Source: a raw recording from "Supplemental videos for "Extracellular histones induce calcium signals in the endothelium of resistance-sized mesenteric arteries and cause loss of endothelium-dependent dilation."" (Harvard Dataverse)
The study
The authors image Ca2+ in the endothelium of small mesenteric arteries opened flat (en face) and exposed to extracellular histones or to GSK1016790A (GSK101), an agonist of the TRPV4 channel. The mouse recordings were made with or without prior depletion of intracellular Ca2+ stores; one further recording is of a human artery loaded with Fluo-4.

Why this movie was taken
It is the TRPV4 agonist condition with store depletion. A live third-order mesenteric artery from a Cx40-GCaMP-GR mouse spent 20 min in 30 µM cyclopiazonic acid (CPA, a SERCA inhibitor) and is filmed in the presence of 100 nM GSK101; when the agonist was added is unknown. Green is GCaMP, brighter with more intracellular Ca2+; red is Ca2+-insensitive mCherry; yellow is overlap. One field, 162 frames about 0.75 s apart, 0 to about 120 s. Each source frame averages 10 consecutive 30 ms exposures, so very fast events are blurred. The video is compressed, contrast-adjusted, cropped and shrunk; brightness cannot be compared between movies. Scale is unknown. It is a representative recording chosen by the authors, with no untreated control deposited.

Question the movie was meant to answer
What does endothelial Ca2+ do, where and when, with a TRPV4 agonist present after treatment to deplete intracellular stores?

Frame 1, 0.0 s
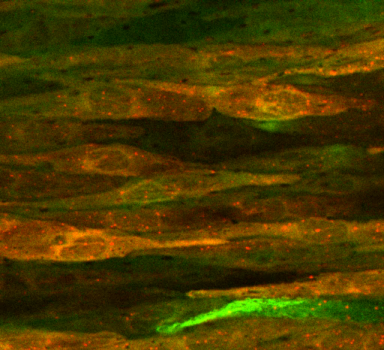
The tissue is the endothelium of a small resistance artery: thin, tightly joined cells stretched along the vessel axis, several with oval nuclei outlined by brighter perinuclear cytoplasm. Cytosolic Ca2+ is normally kept low by SERCA, which pumps it into the ER, and by plasma membrane extrusion. TRPV4 admits Ca2+ from outside; in other work, small clusters of these channels produce local influx events that activate KCa channels and NO synthesis and so relax the underlying muscle, and ER release through IP3 receptors can amplify such signals. After CPA, that ER contribution should be largely lost, so the experiment asks what GSK101-driven entry does by itself. Emptied stores may also open store-operated channels, a second entry route.

Ca2+ is already uneven. One cell has intense GCaMP signal in its tapered end, fading along its body, which suggests entry concentrated there and diluted by diffusion, buffering and extrusion. Fainter GCaMP patches, such as one beside a nucleated cell, may be smaller local rises. Most other cells are dominated by mCherry or dim in both reporters, consistent with low Ca2+ and variable expression; the mCherry puncta are probably reporter accumulated in lysosomes. Without a pre-agonist baseline, one frame cannot show whether TRPV4 caused these rises.

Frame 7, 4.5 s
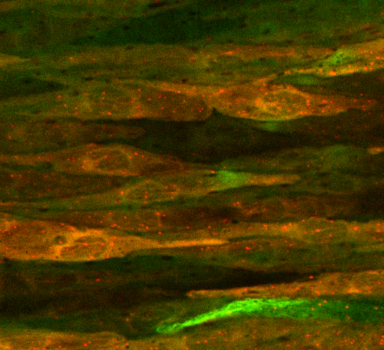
Individual endothelial cells are now raising Ca2+ locally and independently. In the spindle-shaped cell at mid-field, GCaMP brightens from about 2-3 s in one patch between the nucleus and the tip. It strengthens through 4.5 s but stays confined, while the signal around that cell's nucleus dims. A second patch appears at about 3.7-4.5 s in a distant cell near the upper edge, too far away for simple spread from the first. Such sites fit clustered TRPV4 channels opening repeatedly, with buffering and extrusion restricting spread; store-operated entry or incomplete store depletion remains possible.

Meanwhile, the patch beside the mCherry-rich nucleated cell falls until about 3 s, then begins to brighten again by 4.5 s, so it is a local site that closes and reopens within seconds. With SERCA inhibited, its fall probably reflects plasma membrane extrusion, diffusion and perhaps mitochondrial uptake. The intensely bright cell keeps its gradient, suggesting sustained entry or poor clearance, possibly from damage, with no visible wave into its neighbours.

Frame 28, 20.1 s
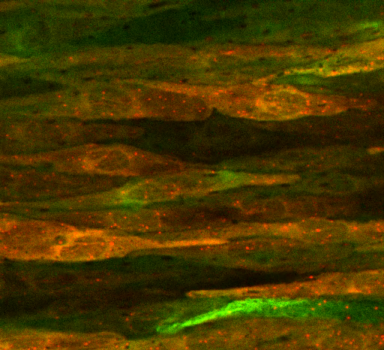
Individual endothelial cells are now running several Ca2+ sites on separate schedules, and some sites fire again. The mid-field spindle cell keeps its first patch active, with dips and a peak near 11 s, for more than 15 s before it weakens. By 17.9 s a second patch has appeared on the other side of the nucleus, with no visible front crossing between them, so this is probably separate local entry rather than spread. The first spot in the cell near the upper edge dims after 5 s, then from 11.9 s the cell rises to a larger, broad peak near 13-15 s that fills much of its visible body and falls by 20.1 s. Its thin neighbour holds a steadier patch.

The patch beside the mCherry-rich nucleated cell flares back to its starting strength near 6 s, then fades by about 9 s. That cell's own narrow neck is active from about 6.7 to 13.4 s, and its nuclear edge flashes at 12.7 and 16.4 s. A cell at the lower edge also opens a site from about 6 s. Recurrence after CPA favours gating of plasma membrane channels, with TRPV4 clusters the likely candidates, over refilling and release of stores; store-operated entry remains possible. The intensely bright cell barely changes, unlike these transient sites.

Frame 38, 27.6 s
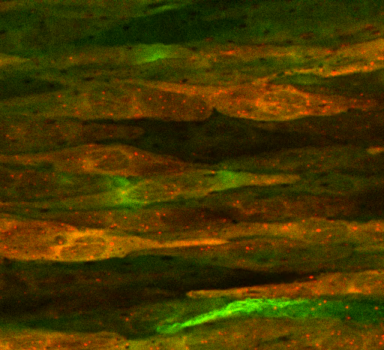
Different cells now open Ca2+ sites of very different durations. Beside the nucleus of the large cell below the spindle cell, GCaMP is just detectable at 22.4 s, forms a compact peak at 23.9 s, then becomes dimmer and broader toward the thin process by 25.3 s, and is nearly gone at 27.6 s. That sequence fits a brief burst of entry followed by diffusion and buffering, and its quick decay suggests that extrusion, probably by the plasma membrane Ca2+ pump, still works with SERCA blocked. A weaker site in a tapered region of a cell above is similarly brief.

By contrast, an upper cell lights a small spot at 23.9 s that widens by 25.3 s and persists, suggesting continued or repeated channel opening. A second patch farther along the same strip has faded by 27.6 s.

The spindle cell keeps both sites active, and the tip-facing end of its nucleus, between them, flashes weakly near 25.3 s. A new patch borders its left-hand site from about 25.3 s, possibly in a neighbour; local spread, gap-junction coupling and separate entry cannot be distinguished. No tissue-wide wave appears.

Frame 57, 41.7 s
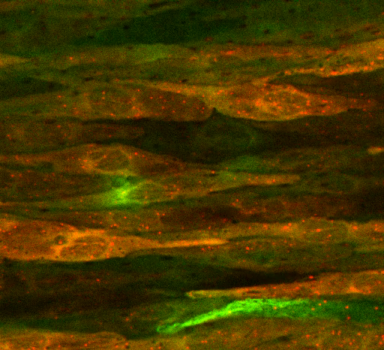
Neighbouring sites in the same endothelial cell now diverge. The spindle cell's tip-side patch fades across the interval, while the site on the other side of its nucleus stays active, dips near 32.0 and 39.5 s, and is strongest at 41.7 s. Such independence fits separate channel clusters gated locally, probably TRPV4, rather than a Ca2+ oscillation shared by the whole cell. With the ER pump blocked, repeated entry is likelier than store release to sustain this site for more than 20 s, though store-operated entry could contribute.

A cell bordering the spindle cell's nuclear end holds its own patch from about 27.6 to 38 s, peaking near 29.8 s, and does not share the spindle cell's later peak. The mCherry-rich cell reuses its narrow neck, rising from about 36.5 s, peaking near 40 s, then showing a weaker, more spread signal. The nucleated cell just above the spindle cell shows brief rises, beside its nucleus near 33.5 s and at its tapered end at 37.3 s. By 41.7 s a dim cell's nuclear outline and a patch just below it brighten, while the persistent upper site finally weakens. Activity changes place without a travelling wave.

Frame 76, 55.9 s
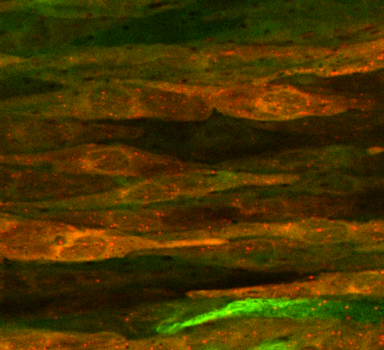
The spindle cell's long-lived Ca2+ site now shuts down: the patch beside its nucleus weakens stepwise from 41.7 s, retreats to the nuclear edge by 49.2 s and is nearly gone by 51.4 s. Closing of a channel cluster, with extrusion outpacing residual entry, probably explains this; local Ca2+-dependent inactivation could contribute. The same cell's tip-side site persists weakly, so the cell has not simply lost its ability to respond.

The large cell flashes at 44.0 s along the upper side of its nucleus, not at the process-facing end it used near 24 s, so it too has more than one perinuclear site. Other sites reuse familiar places. The nucleated cell above the spindle cell flashes at 47.7-48.4 s at the tapered end that brightened near 37 s, and the upper site recovers, peaking near 49.9 s before fading. Repetition at fixed places after CPA fits anchored channel clusters, probably TRPV4, though residual store release is not excluded.

The dim cell's perinuclear rise subsides, while a patch at the lower edge opens from about 47 s and strengthens to 55.9 s. A site at the top edge also stays raised from about 49 s. Activity is still redistributed without a visible wave.

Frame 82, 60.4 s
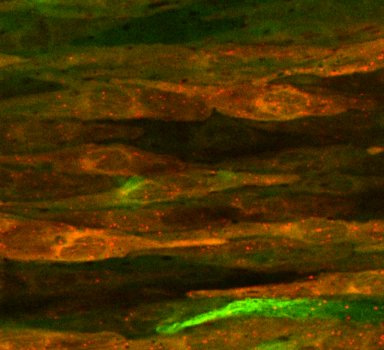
The spindle cell reopens the Ca2+ site beside its nucleus that had shut down by about 51 s. GCaMP along that nuclear edge is close to its surroundings at 58.9 s, rises clearly at 59.6 s and is stronger and broader by 60.4 s. The earlier shutdown was therefore reversible, as expected if channels there closed or temporarily inactivated. Recovery within about 8 s, with SERCA blocked, is hard to explain by refilling and release of the ER, so renewed entry, probably through clustered TRPV4, is more likely; incomplete store block or store-operated entry remains possible.

A faint patch at the cell's upper border, visible at 55.9-57.4 s, dims before the main rise, then the new signal reaches that border too. Whether it belongs to this cell or its neighbour is still unclear. The tip-side site stays weakly active without a matching surge, again showing local control. The lower-edge cell's patch weakens, and no wave leaves the reopened site.

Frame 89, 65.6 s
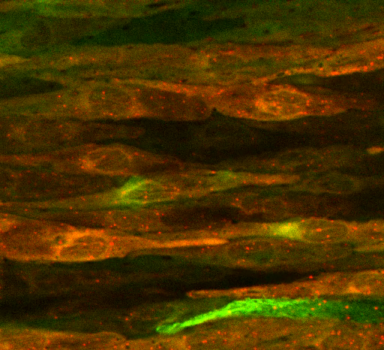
Another endothelial cell now opens a Ca2+ site. In the cell whose nucleus lies beyond the tip of the large cell's thin process, GCaMP is barely raised at 61.9 s, clearer at 62.6 s and strong by 64.8-65.6 s. The signal stays in the cytoplasm on one side of the nucleus and does not visibly enter the adjacent process. This build-up over about 3 s is slower than the large cell's brief flash near 24 s, so channels in a cluster, probably TRPV4, may be opening progressively or repeatedly faster than Ca2+ is extruded.

The spindle cell's reopened site stays active, and its signal extends farther around and across the nuclear region, consistent with Ca2+ spreading from sustained entry. Its tip-side site remains weak and separate. The patch at its upper border dims relative to the main site, while the lower-edge cell's patch disappears. Activity again shifts between cells without a visible wave linking them.

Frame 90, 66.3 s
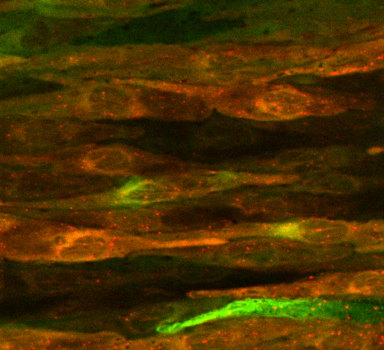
The active endothelial sites hold almost steady over this single 0.75 s step. In the cell beyond the large cell's process, the GCaMP patch stays strong on one side of the nucleus, with no clear further growth or advance along the cell. The spindle cell keeps its perinuclear site and weaker tip-side site at nearly the same strength and extent.

Entry and removal are probably close to balance at these sites. If the channels had closed, diffusion, buffering and extrusion should begin to flatten such local gradients, although GCaMP's own slow unbinding could hide a closure this recent. Continued or rapidly repeated opening of clustered channels, probably TRPV4, therefore remains the likeliest explanation, with store-operated entry possible. No new site is clear beyond frame-to-frame flicker, and neighbouring cells do not visibly join in.

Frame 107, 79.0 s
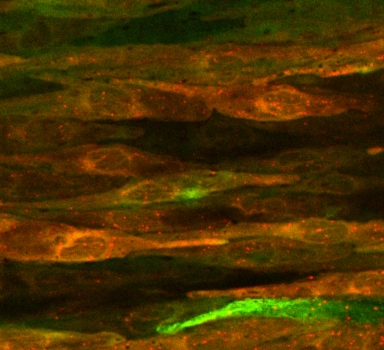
The spindle cell switches its main Ca2+ entry from one end of its nucleus to the other. The reopened site declines gradually from 66.3 to about 74.5 s; the patch at its upper border is gone earlier, by about 68 s, so the two need not share one source. At 76.0 s the tip-facing end of the nucleus, which had flashed briefly near 25 s, opens abruptly, dips at 76.8 s, and by 79.0 s is compact and bright. No front crosses the nucleus, and the new peak far exceeds what remained of the old signal, so diffusion alone cannot explain it. Separate channel clusters, probably TRPV4, more likely opened in turn. The older tip-side patch stays weak.

The cell beyond the large cell's process flares once more at 67.8 s, then loses its patch over about 6 s, ending the apparent balance between entry and extrusion. A second lower-edge cell, separate from the one active until about 61 s, brightens from 67.1 s, peaks at 68.6 s and stays weakly raised. A narrow cell above sustains a confined rise just behind its rounded end from about 67 to 75 s, and a top-edge site raised since about 49 s peaks near 74.5 s before fading. Still no wave links these cells.

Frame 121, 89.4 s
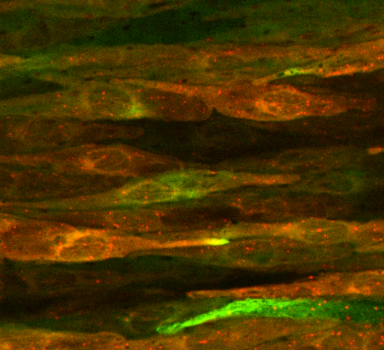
The large cell now shows Ca2+ entry at the tip of its thin process, away from the perinuclear sites it used earlier. GCaMP flashes there three times, at 79.8-80.5 s, near 85.0 s and again from 88.0 to 89.4 s, falling most of the way back in between. A patch just across the border, in the adjoining cell, rises each time, most with the first flash. That repeated pairing makes pure coincidence less likely; gap-junction exchange, overlapping cells and neighbouring entry sites remain possible. So narrow a process holds little cytosol, so even a few channels, probably TRPV4, could raise Ca2+ steeply.

The cell whose nucleus lies beyond the process opens a different site at 84.2 s, along the lower edge of its nucleus. Its signal spreads over the nuclear region by 85.7 s and has mostly faded by 88 s. It starts with the second tip flash, but no rise is visible along the cell between them.

The spindle cell's tip-facing site dips at 83.5 and 85.0 s, then strengthens as a broader area above it brightens from 85.7 s, peaking near 87-88 s, which suggests recruitment of further sites or spread from stronger entry. A thin upper cell peaks at about the same time, and a cell above starts a patch beside its nucleus. Quiet cells lie between them, so this looks more like overlapping independent activity than a wave.

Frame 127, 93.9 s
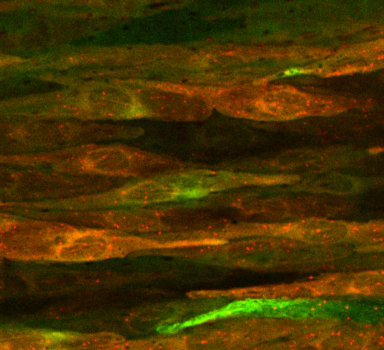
The spindle cell now concentrates its Ca2+ signal back into one site. As the broad rise above fades, GCaMP at the tip-facing end of the nucleus strengthens to a compact peak near 91.7 s, then eases but persists. Because the two areas change in opposite directions, they probably have partly separate entry sites, which weakens simple spread as the explanation for the earlier broad rise. The cell's far tip also brightens modestly from about 92.4 s.

The large cell's process tip loses its signal from about 90.9 s and is near its resting appearance by 93.2 s, so extrusion and diffusion into the process still clear Ca2+ within seconds despite CPA. A narrow cell above flashes only at its rounded end at 93.2 s and has largely faded by 93.9 s, probably a very brief channel opening in a small volume. The lower-edge cell fires again from 90.9 s and remains active. These scattered onsets again fit local gating, probably of TRPV4, rather than a wave.

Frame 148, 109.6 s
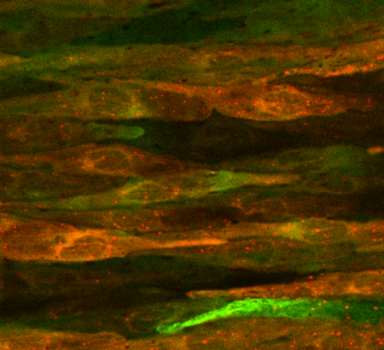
The spindle cell closes its dominant Ca2+ site and returns to the one it used first. The site at the tip-facing end of its nucleus stays compact through 104.3 s, more than 28 s after it opened, weakens at 105.1-105.8 s and is gone by 107.3 s. At 106.6 s a patch opens abruptly at the base of the tapered tip, where activity began in the first seconds, and a smaller rise follows at the upper nuclear border. The new patch brightens as the old one falls, and at 105.8 s no strong front lies between them, so a channel cluster that reopened after more than a minute of near silence is likelier than residual Ca2+ spreading.

The narrow cell above reuses its rounded end, this time holding Ca2+ high from about 100 s to the end, with signal reaching back along the cell by 109.6 s. The same region can thus support both brief and sustained entry, perhaps through longer or repeated TRPV4 openings. In the cell bordering the spindle cell's nuclear end, a rise starts near 95 s and shifts slowly along the cell until about 104 s, by local spread or by sites opening in turn. The pointed end of a cell beside the intensely bright one flashes at 102.9 s. The cell beyond the large cell's process reactivates beside its nucleus from 108 s, on the side used near 65 s, while the lower-edge and thin upper cells fall quiet. Store-operated entry could still contribute, and no wave links these changes.

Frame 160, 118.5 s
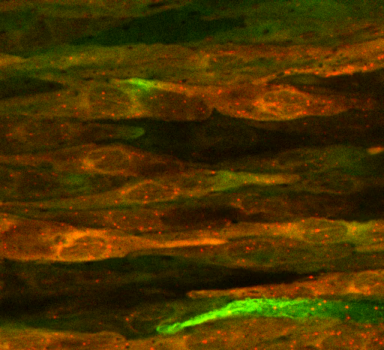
The cell beyond the large cell's process now shifts Ca2+ entry to the opposite side of its nucleus. Its first patch fades by 112.5 s, and a brighter one appears across the nucleus by 114.0 s, then declines over several seconds. Like the spindle cell, it therefore seems to hold separate channel clusters, probably TRPV4, on each side of the nucleus.

The spindle cell's upper nuclear rise fades, while its tapered tip surges at 114.0 s, farther out than before, then weakens. The nucleated cell's tapered end flashes briefly at the same time. These shared onsets could be coincidence; a common trigger is possible, but no visible front connects them.

Near the upper nucleated cell, a narrow cell end brightens abruptly by 115.5 s, dips at 117.0 s and peaks at 118.5 s, suggesting repeated opening. The narrow cell's rounded end slowly dims. Fresh sites still open nearly two minutes in, favouring continued entry over remnant store release, though store-operated channels could contribute.

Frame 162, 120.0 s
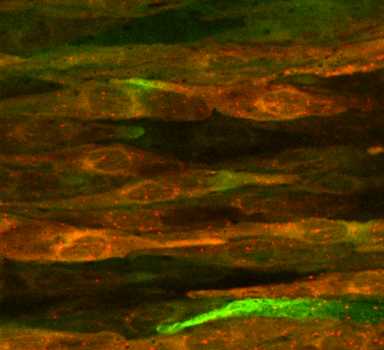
The endothelial Ca2+ sites keep turning over to the end of the recording. In the narrow cell end beside the upper nucleated cell, GCaMP holds near its peak through 119.3 s. By 120.0 s it is slightly softer and extends a little farther along the cell, as expected if entry weakens while Ca2+ diffuses and is buffered. The rounded end below, which had been dimming, fills in slightly, so its entry may be resuming.

A dim cell between the large cell and the intensely bright one strengthens a small patch, while a dim cell above the spindle cell's tip loses a diffuse rise. In the spindle cell, the outer part of the taper eases back, but the patch at the base of the taper holds and stays confined.

Over two minutes, then, CPA-treated endothelium shows asynchronous, recurring local rises without a visible tissue-wide wave. Clustered TRPV4 entry explains this best, but without an untreated control or TRPV4 block, store-operated entry, residual release and spontaneous activity remain possible.

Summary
Endothelial Ca2+ at each site reflects entry through membrane channels against diffusion, buffering and extrusion. CPA should prevent SERCA from refilling the ER, so plasma membrane extrusion probably does much of the clearing. Ca2+ is already uneven at 0 s. One intensely bright cell barely changes; its slow drift is shared by Ca2+-insensitive mCherry. Other cells raise Ca2+ in confined patches on independent schedules. The spindle cell starts at the base of its tapered tip, then holds a site beside its nucleus from about 17 s, shuts it by about 51 s and reopens it at 59.6 s. It uses the opposite nuclear end from 76 to about 105 s and at 106.6 s returns to the taper base. The cell beyond the large cell's process peaks on one side of its nucleus at 65-68 s and on the other at 114.0 s. Events range from flashes of a second or two to sites active for about 33 s. New sites still open near 115 s. Clustered TRPV4 channels gated locally are the likeliest source, but the movie does not identify the channel.

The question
The movie answers this partly. It shows clearly what happens, where and when: local, recurring, asynchronous Ca2+ rises beside nuclei, in tapered ends and in narrow processes, without a visible tissue-wide wave. In the companion GSK101 recording without CPA, rises fill whole cells: about 83% of the field brightens at some time and up to 31% at once, against 31% and 6% here. That fits stores enlarging signals that entry begins, as reported for mouse mesenteric arteries (PMC7139994), although each condition is one recording with its own contrast and unknown scale. With CPA and histones, only about 9% of the field brightens, so CPA need not by itself produce this much activity. The movie does not show that GSK101 caused the rises: there is no pre-agonist baseline, untreated control, TRPV4 block or proof of store depletion. CPA opens store-operated entry in cultured human endothelium, and Orai block reduces CPA-induced relaxation of mouse mesenteric arteries (PMC7985063), so that route remains possible, as do residual release and spontaneous activity. Averaging may hide very fast spread.

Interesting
Three cells use different sites around the nucleus at different times: the spindle cell (65.6 and 93.9 s), the cell beyond the process (65.6, 85.7 and 114.0 s) and the large cell (23.9 and 44.0 s). The perinuclear region may hold separate channel clusters; the switching is clear, the cause uncertain. TRPV4 labelling after imaging, with TRPV4 and store-operated channel blockers, would test this.

One site can produce both brief and long events: the narrow cell's rounded end flashes at 93.2 s, then stays raised from about 100 s. TRPV4 sparklets in cultured human endothelial cells last only 0.04-0.52 s (PMC7139994), so rises lasting many seconds probably sum many openings or reflect slow clearance. I am fairly sure of the pattern, unsure of the mechanism; faster imaging with extrusion inhibited would help.

Some patches pair across apparent cell borders, above the spindle cell (41.7 s) and at the large cell's process tip, where the partner rises with all three flashes (80.5, 85.0 and 89.4 s). Repetition argues against pure coincidence, but gap-junction exchange and overlapping cells cannot be separated. A membrane dye, optical sectioning and gap-junction block could do so.

